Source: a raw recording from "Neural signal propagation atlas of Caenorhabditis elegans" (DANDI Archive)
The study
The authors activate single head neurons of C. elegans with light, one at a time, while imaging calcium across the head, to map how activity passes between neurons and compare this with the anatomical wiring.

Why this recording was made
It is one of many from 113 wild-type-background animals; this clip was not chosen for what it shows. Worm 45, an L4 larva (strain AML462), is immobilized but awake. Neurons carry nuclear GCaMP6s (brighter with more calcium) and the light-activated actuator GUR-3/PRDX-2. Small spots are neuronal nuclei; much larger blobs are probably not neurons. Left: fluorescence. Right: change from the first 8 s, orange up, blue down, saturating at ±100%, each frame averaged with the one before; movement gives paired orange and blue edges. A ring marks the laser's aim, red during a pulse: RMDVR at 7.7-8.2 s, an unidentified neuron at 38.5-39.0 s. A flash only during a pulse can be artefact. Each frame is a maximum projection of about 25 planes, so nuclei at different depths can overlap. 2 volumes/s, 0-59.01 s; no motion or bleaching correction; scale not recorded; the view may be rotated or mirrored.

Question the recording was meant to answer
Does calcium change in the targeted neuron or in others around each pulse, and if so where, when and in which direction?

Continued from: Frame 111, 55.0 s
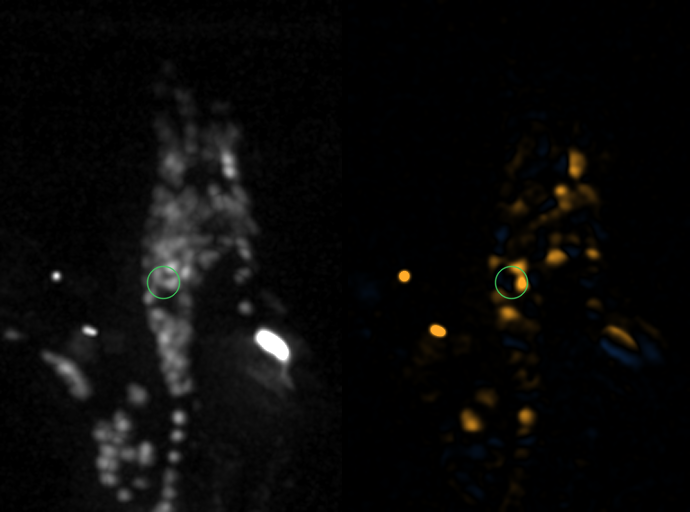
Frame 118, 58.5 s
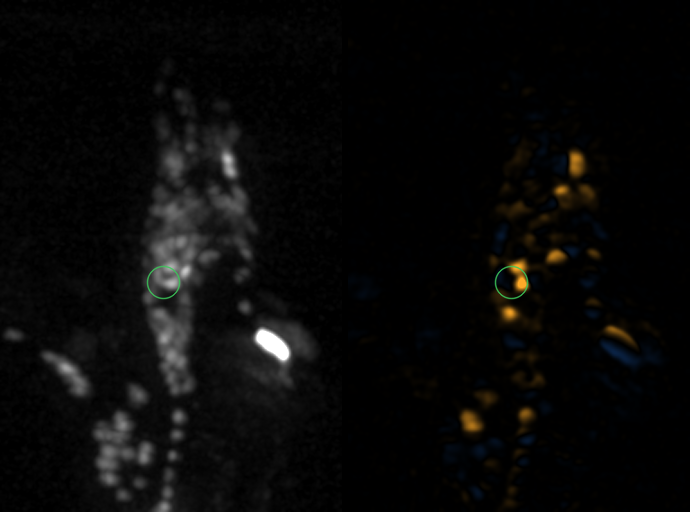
The head network ends the clip still in its active state, with gains around the second target and slow fading elsewhere. The target's inner-edge neuron stays well raised, over 14 s after its rise became clear, as expected of sustained depolarization, but has eased by about a quarter from its peak near 50 s. The neuron at the target's front inner edge has instead climbed to more than double its early level, and the neuron just behind the target stays compact and strong, so activity around this site is still growing. The adjoining loss has gone from its original place; only a thin deficit remains toward the outer edge of the ring, which slight movement could produce. The elongated signal ahead of the probable nerve ring holds, as does the separate-cluster nucleus, while the first cord-like nucleus and the flank neuron beside the rear-edge neuron fade, probably losing drive.

The two round bodies have returned to baseline, completing their transient. The two sharp spots lasted a single volume, their trace at 55.5 s being only averaging, as expected of a brief passing particle or detector event.

Neither pulse produced an immediate, lasting calcium rise in its target; the later, slower changes could reflect indirect effects or spontaneous network activity.

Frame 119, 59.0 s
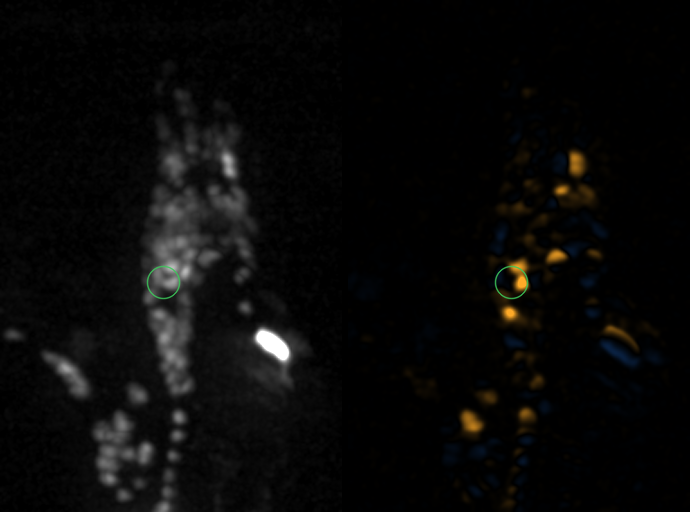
The head network shows no distinct new event in this last half-second and remains in its active state. The second target's inner-edge neuron remains well above its early level, about 15 s after its rise became clear. The neuron just behind it stays compact and looks slightly stronger, though by no more than its earlier fluctuations. The elongated signal ahead of the probable nerve ring and the first cord-like and separate-cluster nuclei also persist. Holding calcium this long probably requires continuing depolarization, through recurrent synapses, gap junctions or the neurons' own bistability.

The diffuse glow beside the bright body dims within one volume, faster than nuclear GCaMP6s would normally decay, so slight movement of non-neuronal tissue is likelier than a calcium change. The nucleus that had lost signal beside the inner-edge neuron is back near its early level, so its decrease was reversible. That fits temporary inhibition or lost excitation better than bleaching, although spill-over from the bright neighbour could hide a remaining deficit. With one pulse per target, the recording can't separate delayed propagation from a spontaneous shift in network state.

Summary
The worm's head neurons signal through graded voltage, and calcium entering depolarized cells brightens their nuclear GCaMP6s. The network was quiet until 8.0 s, when RMDVR brightened only during its pulse. In the same volume one rear-ganglion neuron stepped up and stayed raised, and one nucleus in the main ganglion began losing signal. By 13.0 s a group around RMDVR was rising together. RMDVR itself joined at 14-15 s and was still raised at the end. Early members faded while others joined, including the first cord-like nucleus (clear by 26.5 s), probably through synapses and gap junctions.

The second target, the site of the loss, flashed strongly at 38.5-39.0 s and lost that gain by 39.5 s. A neuron at its inner edge rose from 41-42 s, steeply from 43 s, peaked near 50 s and stayed raised. Further neurons climbed from about 45-48 s around the target and ahead of the probable nerve ring. Two large, probably non-neuronal bodies brightened and faded between 49.5 and about 55 s. The network was still active at 59.0 s, consistent with a self-sustaining state.

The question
The movie answers partly. Neither target showed an immediate calcium rise that outlasted its light: both brightenings (8.0 s; 38.5-39.0 s) ended within about a second and could be laser artefacts, as similar flashes in other recordings suggest. Changes did occur elsewhere. At the first pulse, a rear-ganglion neuron rose by about 40% within a second of onset and stayed up, the change best timed to the light. A flank neuron followed from 9.5 s, a wider group by 13.0 s and RMDVR at 14-15 s. One decrease, at the later second target, became clear at 8.0-8.5 s after a slight earlier drift, deepened to about 40% and reversed after 42 s. After the second pulse no other neuron responded clearly within a second; the inner-edge neuron rose about 2 s after the light and others later. With one pulse per target and ongoing activity, causation is unresolved.

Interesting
First, RMDVR's calcium rose after its neighbours' and stayed raised for over 40 s, although its pulse left no lasting rise, while a distant rear-ganglion neuron stepped up with the light. RMDVR could be recruited by the network and held up by recurrent input or its own bistability. I am fairly confident of both timings, less so of their cause. Repeated pulses, sham trials and RMDVR silencing would test this.

Second, two large round bodies brightened within about 1.5 s, the smaller slightly ahead, and cleared over several more. This could be an intestinal calcium wave, but I have low confidence in their identity, and a depth change is possible. An intestinal marker, a calcium-insensitive reference and longer recordings would test it.

Third, the inner-edge neuron's sustained rise adjoins a compact loss that grew while the head group was active and disappeared as that rise developed. Opposing neurons could explain this. Measured tissue movement was too small and the loss too local and reversible for movement or bleaching to explain it easily, so I have moderate confidence that calcium fell; spill-over may account for the apparent recovery. Identifying and tracking both nuclei in three dimensions, then silencing one, would test it.

